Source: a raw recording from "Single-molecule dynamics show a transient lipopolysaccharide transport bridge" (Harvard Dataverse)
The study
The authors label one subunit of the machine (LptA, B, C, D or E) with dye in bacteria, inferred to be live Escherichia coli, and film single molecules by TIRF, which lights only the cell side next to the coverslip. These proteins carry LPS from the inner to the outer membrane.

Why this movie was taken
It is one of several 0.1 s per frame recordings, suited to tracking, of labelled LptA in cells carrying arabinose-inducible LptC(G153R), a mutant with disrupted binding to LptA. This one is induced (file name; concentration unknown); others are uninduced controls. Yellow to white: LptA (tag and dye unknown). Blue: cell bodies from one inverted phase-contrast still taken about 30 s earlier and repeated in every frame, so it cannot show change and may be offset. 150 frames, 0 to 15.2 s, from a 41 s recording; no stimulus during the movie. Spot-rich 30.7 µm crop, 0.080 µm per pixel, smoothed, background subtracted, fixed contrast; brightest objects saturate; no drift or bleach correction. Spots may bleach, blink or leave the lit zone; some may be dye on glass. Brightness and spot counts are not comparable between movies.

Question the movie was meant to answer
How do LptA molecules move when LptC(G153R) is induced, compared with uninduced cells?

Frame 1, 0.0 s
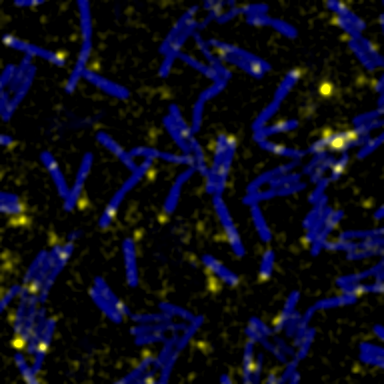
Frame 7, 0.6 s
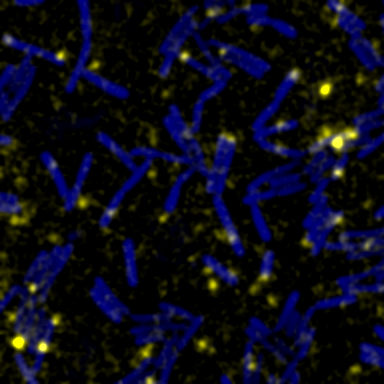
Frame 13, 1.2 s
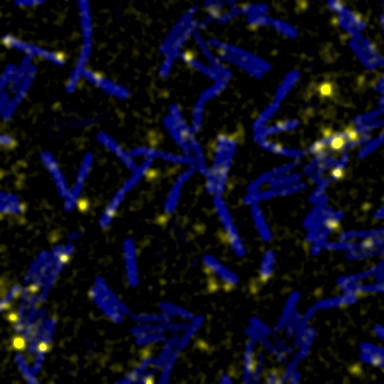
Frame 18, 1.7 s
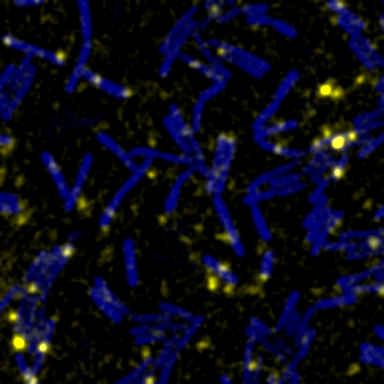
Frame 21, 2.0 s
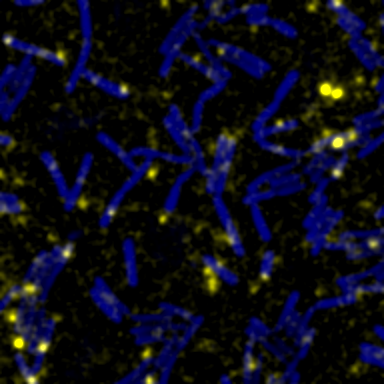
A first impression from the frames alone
A slow-moving LptA class persists in cells carrying the LptA-binding-defective LptC(G153R). Seen and tracked: 53 of 139 longer-lived on-cell signals wandered beyond localisation error, against 7 of 118 off cells, so the movement belongs to cells. Established: soluble periplasmic protein should blur within 0.1 s, and outer-membrane proteins are reported immobile. Inference: a compact molecule that creeps over about 1 µm probably rides on an inner-membrane partner. That is unexpected if the LptC link is disrupted. The carrier could be remaining wild-type LptC on LptB2FG, residual binding to the mutant, LptA-LptA contact, direct membrane association, or LPS carried by LptA. The two uninduced recordings gave lower moving fractions (23 of 75 and 35 of 127), but density and linking errors prevent attributing the difference to induction.

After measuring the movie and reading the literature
Slowly wandering LptA is real, carrier unidentified
In bacteria making a defective docking partner, some molecules of the bridge protein LptA do wander over part of a micrometre within about a second, but the movie cannot say what carries them, and the source study evidently filmed it to measure this kind of movement.

LptA is the periplasmic piece of the bridge that carries LPS between the two membranes. The first reader saw LptA spots wandering on cells that carry LptC(G153R), a mutant detrimental for growth and described in the brief as disrupted in LptA binding. Is the motion real, and does it point to an unexpected carrier?

The carrier cannot be tested here: that needs a second colour or a mutant-only strain. The track counts are also weaker than they look. I found nearly the same contrast, 44 of 112 moving on cells and 3 of 54 on glass, but fixed spots that blink fast at the on-cell density fool the linker to a similar degree, and with tight linking the excess is not clear.

A test without linking settles the motion. If spots really move, they reappear 0.24-0.48 um away more often after a short delay than after a long one. In sparse on-cell regions they do, from 0.1 to 1 s, in 14 of 14 testable blocks (82+-11 per 1000 spots at 0.2 s). Off cells they do not, and five kinds of fixed emitter, analysed identically, give zero or negative values. Smoothing, cropping and background subtraction apply equally to the glass spots, so they do not explain it; drift is under 0.07 um in 15 s. The excerpt is spot-rich and 15 s long, so the fraction is not a population estimate, and 0.1 s exposure favours slow molecules.

The speed is only loosely set. The rise and slow decay resemble D of 0.05-0.2 um2/s, but faster molecules (0.5-1) also contribute to this test for several frames, and no simulation fits every delay.

The signal repeats in two of three other induced movies and is marginal in the third. Both uninduced movies show it weakly. Mobile share is 0.29, 0.41, 0.18 and 0.08 in four induced movies against 0.07 and 0.08 in two controls. So the class may be commoner with the mutant, not merely persisting, but one induced movie matches the controls, two have no cell mask, and the controls share a day and are more crowded.

An inner-membrane-linked assembly not anchored to the outer membrane is plausible. Yet proteins of both membranes show confined motion, wild-type LptC may remain, and weak binding is possible. The record assigns the data to the tracking experiment; the paper could not be opened, so I infer that its Figure 2c already plots this mobility. What is left as new, an LptC-independent carrier, has no direct support.

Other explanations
1) Linker swaps between fixed blinking neighbours. Can account for much of the raw 39%, but not the pair ring, which is zero or negative in every fixed null. As the whole account about 3%.
2) Faster soluble or weakly held LptA (D 0.5-1). Makes a ring to 0.3-0.5 s in sparse regions, but with the wrong time shape. As the whole account about 10%; as a contribution likely. Simulations did not include D of several um2/s.
3) Cell wobble or drift. Drift is small. Cell-by-cell wobble was not measured separately; steady spots are visible at fixed places on a rod. About 3%.
4) Carrier alternatives: remaining wild-type LptC, weak binding to the mutant, LptA-LptA contact, membrane association, LPS cargo, or confined motion of outer-membrane complexes. Not separable here; remaining LptC contact is simplest (inference).
5) Free dye or cleaved tag in the envelope: no dye control; not excluded, about 10%.

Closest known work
PMC10842706 (source; tried, not readable): same data, evidently the same measurement; unverified.
Nearest paper opened: PMC5147803 (by keyword): single-molecule tracking in live E. coli finds inner-membrane TonB and outer-membrane FepA both confined, radii about 0.27 and 0.18 um. Same kind of envelope-confined mobility; different proteins and no bridge. It also shows outer-membrane proteins are not strictly motionless, which weakens the first reader's step to an inner-membrane carrier. Left as new against it: slow LptA motion under LptC(G153R), which the source paper probably already plots.
PMC4986956 (by keyword): G153R is detrimental for growth; no imaging.
PMC12498426 (by keyword): cites the source; calls the jelly-roll associations that form the bridge transient and modulated by LPS or ADP-vanadate; NMR of LptB2FGC.
PMC11458178 (by keyword): cites the source only for LPS transport.
PMC5575297 (abstract only): monomeric LptA supports viability; LptC-LptA complex in vitro.
PMC9972910 (by keyword): no match for G153R. PMC13742822 and PMC12738788 (by keyword): no match.

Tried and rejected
Raw moving fractions as proof: rejected, because fixed-blinker simulations reach comparable fractions. Tight 3 px linking: no clear excess over the null; it also breaks moving tracks. Pair analysis in crowded regions: unresolved neighbours push it negative, including both uninduced movies, so sparse regions were used and the nulls rerun the same way. 'Fast diffusion shows only at 0.1 s': withdrawn after a check. 'Spots at both ends stay put while another shifts' as a wobble test: withdrawn, a check shows steady spots but no measured contrast. First injection script printed nothing.

